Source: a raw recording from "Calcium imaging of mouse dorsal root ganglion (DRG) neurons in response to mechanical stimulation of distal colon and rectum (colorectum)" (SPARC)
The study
The authors keep the colorectum, spinal nerves and T12 to S1 ganglia connected in a warm bath, stimulate the colorectum mechanically and then chemically, and image responses of sensory neurons, to learn which stimuli colorectal afferents respond to and where they lie.

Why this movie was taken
It is one of many recordings across ganglia, mice and stimuli, not chosen for what it shows. It is the L2 ganglion of a female, 18.5 weeks, zymosan group (not explained in the record). The file name suggests graded distension, probably 15 to 60 mmHg; onset times are not recorded. "Lyr1" is unexplained, possibly a focal layer. VGLUT2 sensory neurons express GCaMP6f (brighter when calcium rises); only a small share serve the colon. Widefield. Top: fluorescence, reduced in size. Bottom: same field, aligned and lightly smoothed, each spot's rise over baseline relative to its surroundings (black none, white 4%). It hides field-wide changes; focus shifts, movement or debris can light it up, and rings or crescents during shifts are probably dust. 175 frames span about 35 s (timed from other recordings), one kept in 12, so brief events can be missed. Scale unknown.

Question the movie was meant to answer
Do any neurons in this ganglion change calcium during colorectal distension, and if so which, when and where?

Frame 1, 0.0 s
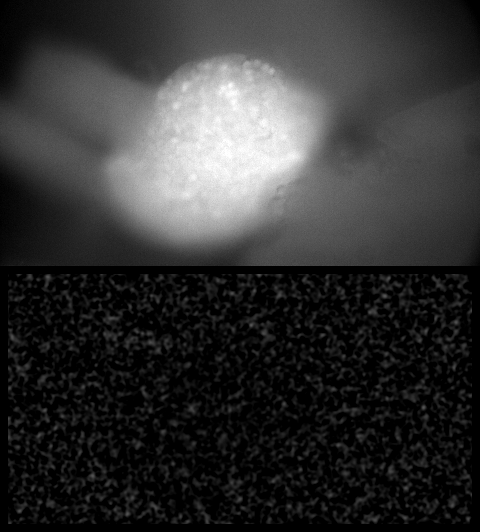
The L2 ganglion holds the cell bodies of sensory neurons whose single axon splits, one branch running out to peripheral tissue and the other into the spinal cord. A few may supply the colorectum through the lumbar splanchnic nerve, although mouse tracing places that nerve's colorectal neurons mainly in T10 to L1 [PMC12401814], so L2 may lie at the edge of the supply. When distension stretches the gut wall, mechanically gated channels in colonic endings depolarize the terminal. Spikes travel along the nerve to the ganglion, and those that invade the soma open voltage-gated calcium channels, so GCaMP6f brightens in that cell within a fraction of a second and fades over roughly a second or more. The experiment asks which somata respond as pressure rises, presumably in a gut exposed to zymosan, which in other mice heightens the reaction to colorectal distension [PMC3477568].

At present the neurons look quiet. VGLUT2 somata pack the ganglion as rounded profiles, sharpest over its domed edge and blurred where the tissue curves out of focus, with dimmer strands, probably nerve or root, leaving it. Some somata are brighter than others, but resting brightness also reflects reporter level and depth, so it does not mark activity. The relative-change map shows the same fine grain inside and outside the ganglion, with no soma-sized rise. Activity shared by the whole ganglion would be hidden there.

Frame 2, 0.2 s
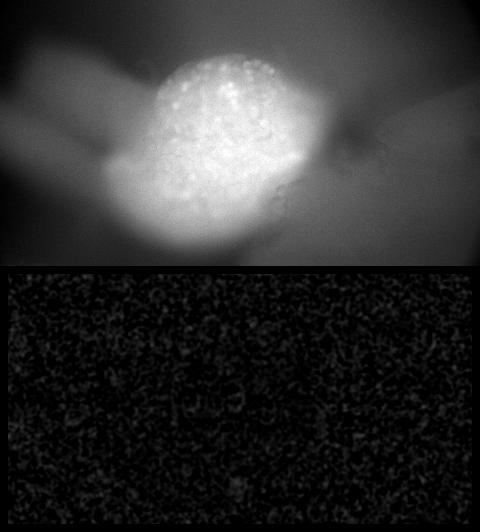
The sensory neurons stay mostly quiet, with no sharp soma separating from its neighbours in the relative-change map. A short burst of spikes reaching a cell body should load enough calcium for GCaMP6f to begin brightening within 0.2 s, so probably none of the in-focus cells started firing strongly here. Single spikes may raise somatic calcium too little to clear the grain, and deeper cells are blurred by overlying tissue. One soft patch in the ganglion's deep, blurred end is faintly raised at 0.2 s. It could be an out-of-focus cell still clearing calcium from earlier firing, but a single weak frame cannot show that.

The few faint arcs within the ganglion are as weak as the grain outside it and do not fill a cell body, so they fit a slight tissue or focus shift better than calcium entry. Silence does not yet tell us whether colonic afferents are present: the colorectum may still be undistended, or the pressure may be below their threshold.

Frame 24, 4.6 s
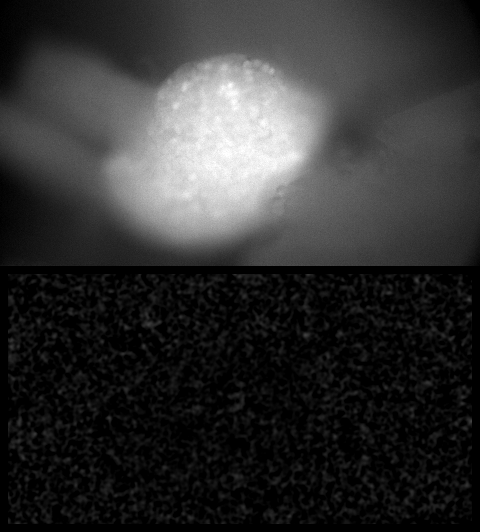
One neuron in the deeper, blurred part of the ganglion may load a little calcium early on, while every in-focus soma stays at rest. Its soft patch rises at about 1.4 s, peaks near 1.6 s and fades over the next second or two, with a weaker second lift near 2.7 s. The ganglion holds still throughout, so movement is an unlikely cause, but the rise barely clears the grain and would mean only a few spikes. A small spot on the dome at 1.4 to 1.6 s is too brief to count. From about 4 s no soma rises, so no afferent is being driven strongly, or the gut is not yet distended.

The clearest local rise, at about 1.0 s, lies just outside the dome, beside the blurred nerve or root, where no cell bodies are resolved. It is crescent-shaped and shifts position over the next second or so, next to a darkened patch, which suits a drifting particle or slight movement better than calcium entering a neuron. A fainter speck at the dome's edge at the same moment does not persist. The weak arc inside the ganglion is there again without growing, which supports the earlier reading of a small shift.

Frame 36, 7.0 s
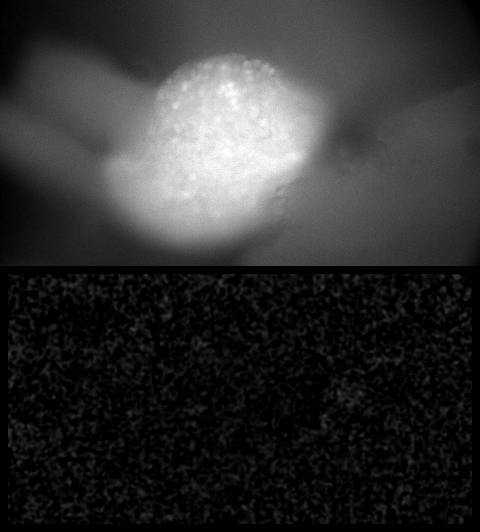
The ganglion's neurons still give no resolved calcium response. No soma on the dome brightens and holds above its neighbours, so any colonic afferents among the in-focus cells are either not driven or fire too little to detect.

What does change, from about 6.6 s, is a faint, diffuse rise in the dark gap beside the ganglion, still there at 7.0 s with a weak trail along the ganglion's flank. It is several cell bodies wide and lies where no somata are resolved. Activity in out-of-focus axons cannot be excluded, but the gap is so dim that a little stray light from the bright ganglion would register as a sizeable relative rise. At the same moment the ganglion itself begins to slide, by only a small fraction of a cell's width, after six seconds of holding still, so displacement is the likelier cause. Distension tugging on the attached nerves could cause that, but nothing here shows when pressure rose.

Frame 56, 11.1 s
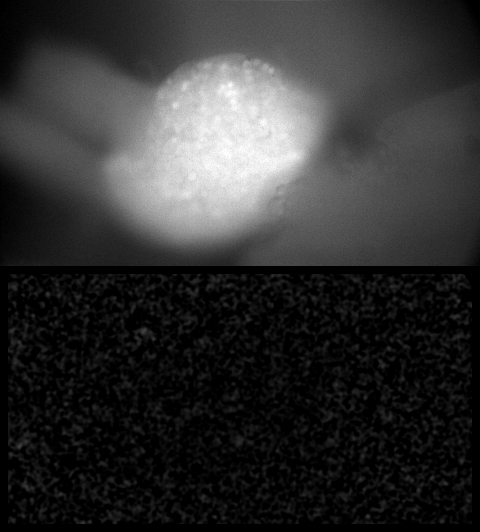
A neuron in the deeper, blurred tissue may be taking up a little calcium again. Its soft patch climbs steadily from about 10.5 s to 11.1 s, at the same place where a similar faint rise came and went near 1.6 s. Recurrence at one spot suits a weakly firing cell better than noise, but the rise is still barely above the grain. The bright somata of the dome and the small cells at its rim keep their pattern; a soft patch near the dome's edge at 9.1 to 9.5 s is as weak and accompanies a change in the debris nearby, so it does not count.

The diffuse rise in the gap beside the ganglion is gone by 7.6 s and does not return. The ganglion finishes a small slide at about that time and then stays displaced, while no soma changes with it. That favours tissue movement over sustained axonal firing.

A weak patch also comes and goes beside the dome, at the edge of the blurred nerve or root, clearest at 11.1 s. It coincides with a faint ring in the fluorescence, where no cell bodies are resolved, so it is probably a drifting particle. Colonic afferents here may be unstretched, below threshold, out of focus or absent.

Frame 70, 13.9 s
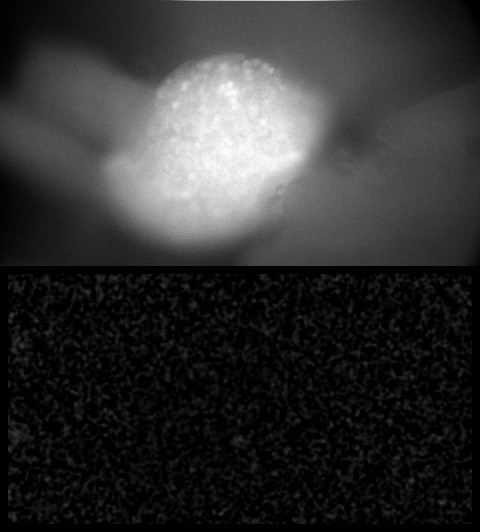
The deeper neuron seen at 11.1 s may be starting to take up calcium again. Its patch falls back by about 11.7 s, then reappears in the same place at 13.7 s and grows by 13.9 s, wider than the sharp somata of the dome, as light from an out-of-focus cell body would be. Repeated small rises at one spot suit a weakly driven afferent firing a few spikes, with calcium cleared between bursts. The ganglion slides by a small fraction of a cell's width at about 13.4 s, however, so movement over uneven tissue could add to this rise; further growth would favour firing.

The in-focus somata give no clear response. A small spot near the middle of the ganglion lifts at 13.3 to 13.5 s, but it is weak and gone by 13.7 s. The patch beside the dome moves slightly, becomes a ring at 12.5 s and then fades, which strengthens the reading of drifting debris rather than calcium in an axon or soma. Nothing yet ties either rise to distension.

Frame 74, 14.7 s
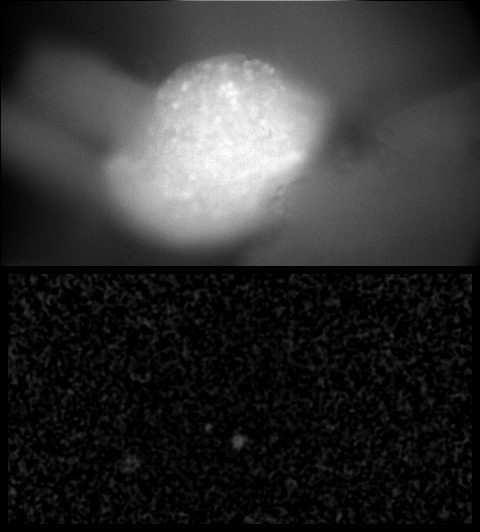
At least one sensory neuron in the deeper, blurred part of the ganglion now appears to be taking up calcium. The 13.9 s candidate brightens by 14.1 s, peaks near 14.5 s and is still up in the same place at 14.7 s, which noise would rarely do. This suits a soma receiving repeated spikes, with each adding calcium before the last is cleared, and its soft outline fits a cell below focus. The rise is only about 1%, partly because light from overlying tissue dilutes it.

A smaller, sharper spot a few cell widths away appears at 14.1 s, dips at 14.5 s and is rising again at 14.7 s, so it is probably a second neuron, nearer the focal plane and firing its own bursts. A third, diffuse patch climbs from about 14.3 s toward the ganglion's nerve end; it may be another deep neuron, its light spread by the tissue above. Near-simultaneous onset would fit a shared input such as distension, but the pressure is unknown. A crescent beside the dome and a ring at its edge show that slight movement or debris is also present.

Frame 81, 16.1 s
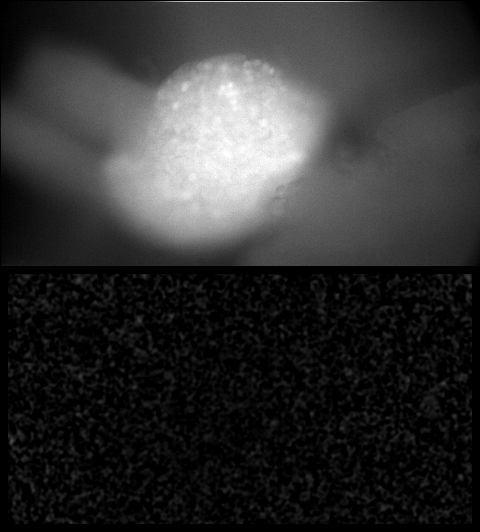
Two neurons, and probably a third, have fired briefly and are now clearing their calcium, each on its own schedule. The larger, softer cell is already fading at 14.9 s, is barely visible at 15.1 s and is lost in the grain by 15.3 to 15.5 s. Meanwhile the smaller cell makes a second, higher rise, peaks at 14.9 to 15.1 s, halves by about 15.3 s and is gone by 15.9 s. The ganglion slides back by a small fraction of a cell's width at about 14.6 s, but that would hardly dim one cell while lifting its neighbour, so separate spike bursts are the better reading. Decay within about a second fits GCaMP6f once firing stops and calcium is pumped out or buffered.

The diffuse patch toward the nerve end peaks at 14.7 to 14.9 s and fades by 15.5 s, a rise and fall like the other two, so a deep, out-of-focus neuron is a fair reading. Such short transients suggest brief bursts, perhaps rapidly adapting afferents answering a pressure step, or spontaneous firing; without pressure times these cannot be separated. The weak patch beside the dome at 15.7 to 15.9 s is probably debris, given the faint ring there.

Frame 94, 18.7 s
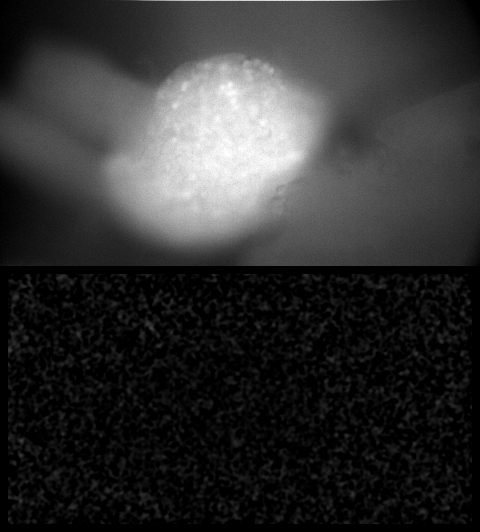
The neurons that fired near 14 s have returned to rest. None of them lifts clearly above the grain between 16.1 and 18.5 s, though the larger, deep cell's patch is faintly up again at 18.7 s. One small, soma-sized spot elsewhere on the dome stands out at 16.5 to 17.1 s, clearest at 16.7 s. It may be another neuron firing a few spikes, but it appears only this once, so it remains a candidate. Another burst like the one near 14 s should have left calcium raised for several of these frames, so repeated strong firing is unlikely. If pressure is being held, this near-silence would fit rapidly adapting afferents, whose firing stops as the gut wall settles at its new stretch. It would fit spontaneous bursts equally well, and a slowly adapting afferent would be expected to keep firing.

The ganglion slides slightly again at about 18.5 s, just before the deep patch lifts, so that rise may owe something to movement. The patch beside the dome sharpens into a crescent at 17.3 s and is lost by 17.9 s. It lies where no somata are resolved, so it is probably the same debris moving slightly, not axonal calcium.

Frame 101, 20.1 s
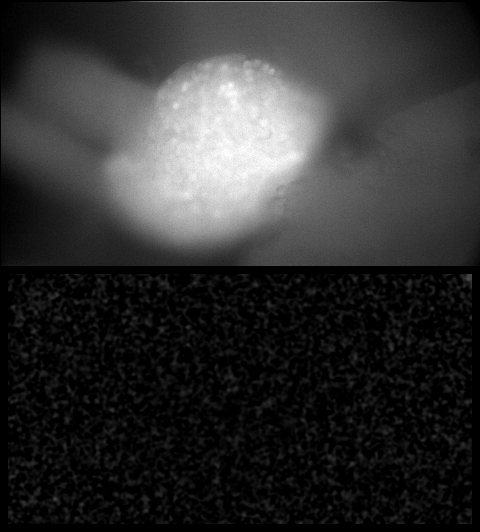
The larger, deep neuron that fired near 14 s may be firing weakly again, while the rest stay close to rest through 20.1 s. A faint, soft patch at exactly its site lifts from about 18.7 to 19.3 s and weakens by 19.5 s. Its place is the best argument for a few spikes in that cell. Against it, the patch barely clears the grain, and the ganglion sits slightly displaced from 18.5 to 20.0 s, which could brighten an uneven spot. No other soma gives a rise and decay, and the sharp somata of the dome keep their pattern. About five seconds without a clear burst argues against strong, sustained firing by a slowly adapting afferent in view, though it does not show whether the gut is still stretched.

Beside the dome, the recurring mark changes from a streak at 18.9 s to a broken arc at 19.3 s and a speck at 19.9 s, then disappears. A soma or axon would keep its shape, so this further supports drifting debris.

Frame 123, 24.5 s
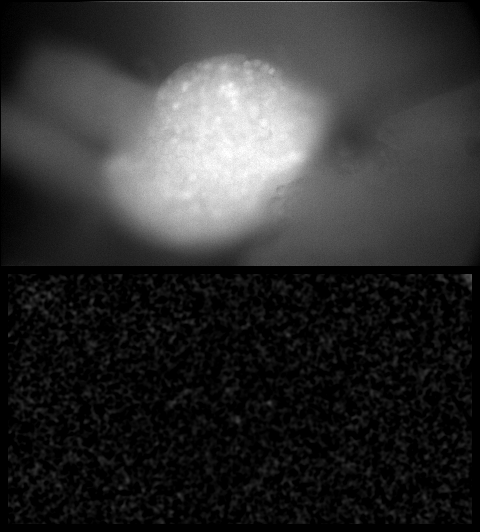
A neuron near the middle of the ganglion fires a clear burst. Its sharp, soma-sized spot begins to lift at about 23.1 s, climbs steeply from 23.5 s, peaks at 23.9 to 24.1 s and has fallen to about half by 24.5 s. The ganglion holds still from 20.3 s onward, so this is not movement: calcium builds up over several spikes and is then cleared. The spot is as sharp as the in-focus somata, so this cell lies near the focal plane.

A second, softer cell deeper in the tissue rises with it, is clearest at 23.7 to 23.9 s and is gone by 24.3 s; the same spot had lifted faintly near 22.1 s, which favours a neuron over noise. The larger, deep cell of the 14 s burst also lifts weakly at 20.7 to 21.1 s, just after the tissue slides at about 20.1 s, so that rise is uncertain. The onset of two cells within half a second would fit a shared input, but the pressure is unknown.

Faint arcs inside the ganglion from about 20.5 s do not fill cell bodies, and the speck toward the flank at 24.5 s lies among them, so these are probably dust.

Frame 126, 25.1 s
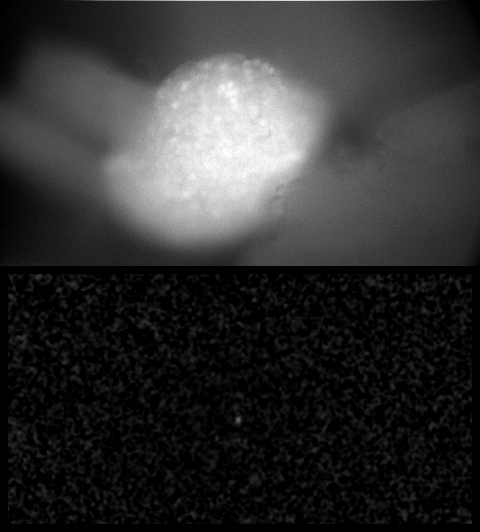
The middle neuron begins a second burst before its first has fully cleared. Its calcium dips at 24.7 s to less than half the 24.1 s peak, then turns upward at 24.9 s and again at 25.1 s, when it is the clearest local rise in the field. Renewed growth from a raised level suits a cell receiving another run of spikes. The ganglion slides slightly at about 25.0 s, but the upturn stays in the same sharp spot and the first burst came while the tissue was still, so movement is not needed to explain it. The faint arc within the ganglion and the speck toward its flank are lost by 24.9 s, as dust would be when the tissue shifts.

The rise is small, so firing is probably modest. A soft patch in the deeper tissue at 25.1 s, at the site of the larger cell of the 14 s burst, is still too weak to count. If the middle cell is a colonic afferent, two bursts about a second and a half apart could answer one rising stretch, but spontaneous firing fits equally well.

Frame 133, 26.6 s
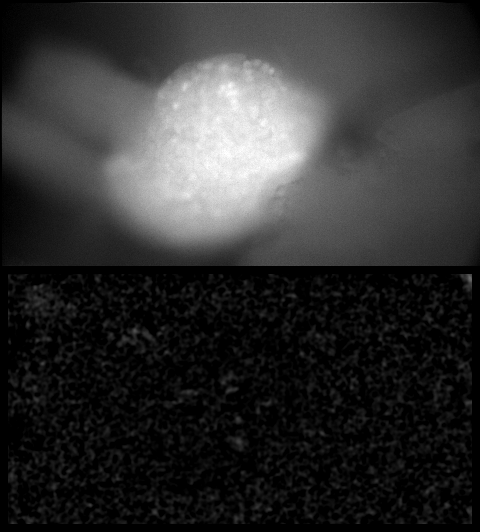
The middle neuron peaks in its second burst while the larger, deep neuron of the 14 s burst fires again beside it. The middle cell is highest at 25.5 to 25.7 s, falls by about half by 26.4 s and is still raised at 26.6 s. The softer patch next to it appears at 25.3 s, is clearest near 25.7 s and remains up at 26.6 s. It lies exactly where the larger cell fired near 14.5 s, and has the same broad outline, so it is that neuron repeating its response and not stray light from its neighbour. Its rise is a little over half as large as before. Separate timing again points to separate spike trains, although a shared input could drive both cells.

The ganglion sits slightly displaced from about 25.0 to 26.5 s, which could add to the deep cell's rise, then slides back, and weak patches and arcs appear along the nerve, beside the dome and inside it. Both cells stay raised after the slide back, so movement alone does not explain them. Gut movement could tug the attached nerves, though a bath disturbance could do the same.

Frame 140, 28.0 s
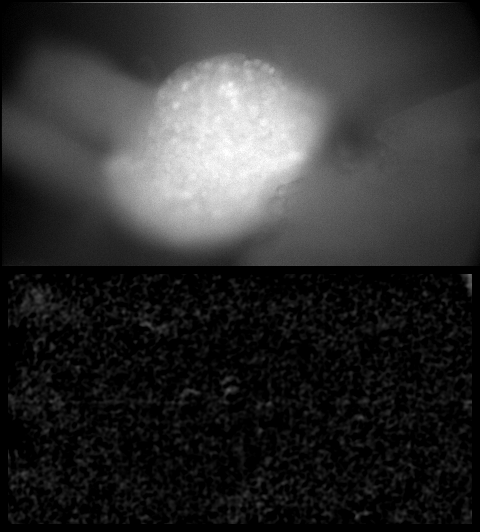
Both neurons active near 25.7 s return to rest. The middle cell is still faintly raised at 26.8 s and is lost by about 27.2 s. The larger, deep cell holds on at 26.8 s, after a small dip near 26.4 s, and drops into the grain by 27.2 s. The arcs that mark the displaced tissue stay on to 28.0 s while both cells fade, so these decays are calcium being cleared, not the shift. No other soma rises and decays through 28.0 s, and no slowly adapting response builds.

The paired arcs inside the ganglion hold their shape and do not fill cell bodies, as expected of dust in the light path while the tissue sits slightly displaced. The streak beside the dome keeps changing outline, like debris. A diffuse rise over the blurred nerve also persists; axonal calcium cannot be excluded, but the continuing shift is the simpler cause. Displacement could reflect a distended gut pulling on its nerves, but that is a guess.

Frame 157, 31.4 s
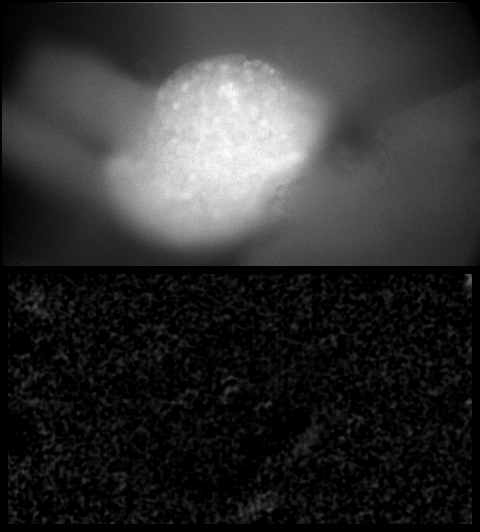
The ganglion's sensory neurons stay at rest through 31.4 s. No soma on the dome, among the deeper cells or at the site of the 25 s pair fills in, grows and decays. Repeated strong firing would have built up enough calcium to show across several of these frames, so no slowly adapting response is evident, although sparse spikes and single brief bursts could be missed.

The whole ganglion seems to move again at the end. At 31.4 s a broad, weak rise runs along its deep flank, paired with a darkened zone just inside the edge, while the debris there changes appearance. Such pairing fits a bright edge shifting or refocusing better than calcium entering axons or somata. The arcs inside the ganglion hold their place and weaken by 31.4 s, as dust would once the tissue shifts again. The diffuse rise over the blurred nerve lingers without propagating, so it still gives no good evidence of axonal firing. Changing pull from the gut is possible, but so is bath movement.

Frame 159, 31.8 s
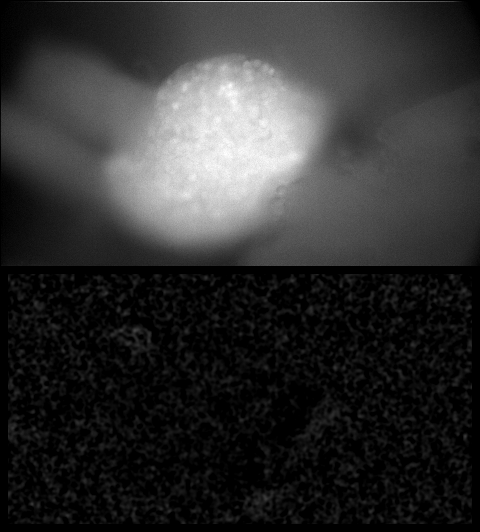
The ganglion's sensory neurons remain at rest while the preparation moves again. No soma on the dome, in the deeper tissue or at the sites of the earlier transients fills in from 31.4 to 31.8 s, so this movement comes with no detectable burst of firing.

The arcs inside the ganglion nearly vanish by 31.6 s, just as the diffuse rise over the blurred nerve weakens and the debris on the deep flank changes appearance. Axons and somata would have no reason to change together with dust, so a shared shift or refocusing explains all three and further weakens the case for axonal calcium in the nerve. The paired rise and darkened zone along the flank persist but soften. The broken ring beside the dome returns where the drifting debris sat earlier, and no cell bodies are resolved there. A change in the gut's pull on its nerves could move the ganglion this way, but that is a guess, and bath movement would look the same.

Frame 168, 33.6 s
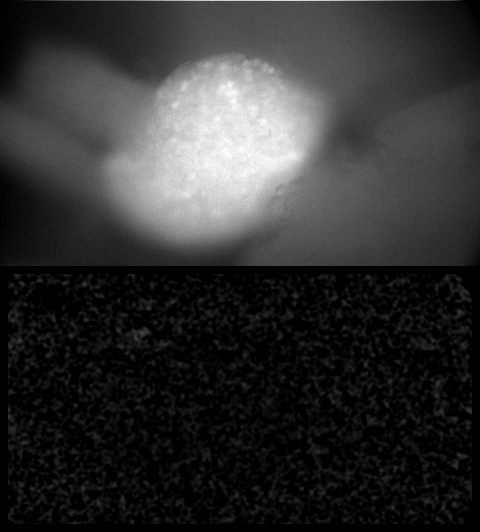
The ganglion's sensory neurons remain at rest through 33.6 s, although the tissue steps once more. At about 32.3 s the whole ganglion slides by less than a tenth of a cell's width and stays there, not back where it started but close to the position it held around 25 to 26 s. The rise along the deep flank and its darkened partner both disappear between 31.8 and 32.2 s. Somatic calcium usually clears more slowly than that, and its clearance would not erase a darkened zone at the same moment, so the pair came from movement or refocusing, not firing.

With that artefact gone, the silence is easier to trust: no soma on the dome, in the deeper tissue or at the sites of the 14 s and 25 s transients gives a clear rise and decay. A slide of the same kind near 25 s accompanied firing, but this one does not, so displacement alone does not excite these cells detectably or light them up strongly.

The mark beside the dome loses its ring shape by 32.2 s, flickers, then returns as a small patch at 33.4 to 33.6 s. No somata are resolved there, so drifting debris remains the likelier source.

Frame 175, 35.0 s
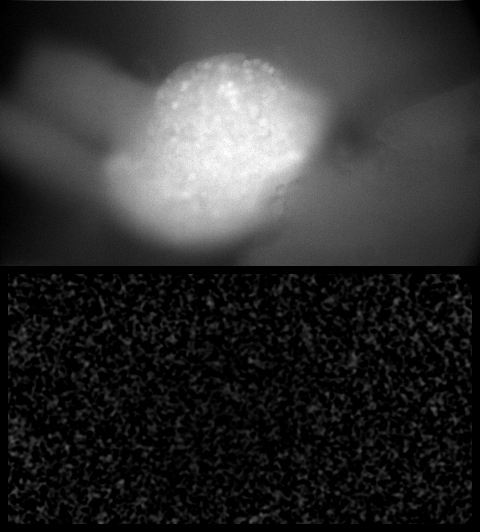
The ganglion's sensory neurons end the recording close to rest. No soma on the dome, in the deeper tissue or at the earlier transient sites gives a clear rise and decay from 33.6 to 35.0 s. The mark beside the dome fades, returns as a small arch at 34.6 to 34.8 s and is lost by 35.0 s, again where no cell bodies are resolved, so drifting debris remains likelier than calcium. At 35.0 s the grain strengthens inside and outside the ganglion alike, so it is noise, and it could hide a very small rise.

Over 35 s, then, a few neighbouring neurons gave small, brief transients. The larger, deep cell fired near 14.5 s and again near 25.7 s, a sharper cell beside it twice between 14.1 and 15.1 s, and the middle cell twice, at 24 and 25.7 s, the first time with a weaker, deeper cell. None stayed active for more than about four seconds. Such activity would fit a few rapidly adapting colonic afferents meeting pressure steps, but spontaneous firing fits as well. Pressure timing and responses that recur at the same step would be needed to separate them.

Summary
Sensory neurons in the L2 ganglion send one axon branch to peripheral tissue and one to the spinal cord. Stretch of the colorectum opens mechanically gated channels in colonic endings. The resulting spikes can invade the soma and admit calcium, which GCaMP6f reports.

Most neurons in view showed no resolved response for all 35 s. A small group near the middle of the ganglion, within several cell widths of each other, fired brief bursts. A larger, out-of-focus cell rose from 13.7 s, peaked near 14.5 s and faded by about 15.4 s, then fired again, more weakly, from 25.1 to 27.2 s. A sharper cell beside it peaked at 14.3 s and again at 14.9 to 15.1 s. A third, also sharp, peaked at 24.1 s and again at 25.7 s, returning to rest by 27.2 s. A fourth, softer cell rose with it at 23.7 to 24.1 s. A diffuse patch toward the nerve end at 14.3 to 15.5 s was probably a fifth, deep cell. All these rises were about 1 to 2%. The larger cell may also have lifted faintly near 1.6, 11, 19 and 21 s.

The ganglion slid in small steps, less than a tenth of a cell's width, from about 7 s to 32 s. Arcs inside it were probably dust, and the changing mark beside the dome probably debris. No sustained response appeared.

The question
The movie answers this partly. Three neurons changed calcium clearly and two more probably: the group at 13.9 to 15.7 s, best seen at 14.3 to 15.1 s, and the group at 23.5 to 27.0 s, best seen at 23.9 to 24.1 s and 25.3 to 25.9 s. The larger cell took part in both. The frames at 0.0, 9.9, 17.9 and 33.0 s show the ganglion otherwise quiet, and 28.0 s shows movement arcs without a filled soma. The movie cannot show that distension caused the transients, because the pressure times are unknown. In other recordings of this ganglion the same somata, apart from the sharper 14 s cell, also fired at unrelated times, some during fluid flow along the lining and not distension. Spontaneous activity, or sensitivity to both stimuli, is therefore as likely as a distension response. Mouse tracing places splanchnic colorectal neurons in T10 to L1 [PMC12401814], so these L2 cells may not serve the colon at all. Weak firing, deep cells and activity shared by the whole ganglion could be missed.

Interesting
1. Neighbouring cells fired nearly together twice, each time with its own decay. They could share a peripheral input. In mice with colonic inflammation, coupling between satellite glia rises and makes neurons more excitable [PMC4602093], and adjacent neurons fire together in nerve-injured ganglia [PMC12140901]. The clustering is fairly convincing, its cause only a guess. Repeated pressure steps with and without gap-junction blockers, plus retrograde colonic tracing, would help.

2. Every transient was brief here, yet another soma, silent in this movie, stayed active for several seconds during a second distension recording of the same ganglion. Long responses can therefore be detected, and their absence here means something for resolved cells. Bursts could be rapidly adapting or spontaneous, as in neurons serving an inflamed paw [PMC11017743]. Logged pressure, undistended controls and nerve block would test it.

3. The ganglion slid at about 7, 13.4, 18.5, 25 and 32.3 s, with returns after 1 to 1.5 s at 14.6, 20.1 and 26.5 s. The larger cell's rises near 14, 19 and 25 s began within about half a second of a slide, but those near 1.6 and 11 s did not, and the slide at 7 s brought none. Pressure steps or gut contractions might move the tissue and drive the cell together, or movement might simply add to its brightness; similar slides occur in recordings with fluid flow. The timing is measured, the cause unknown. Simultaneous gut video and pressure, and a pinned nerve, would separate these.

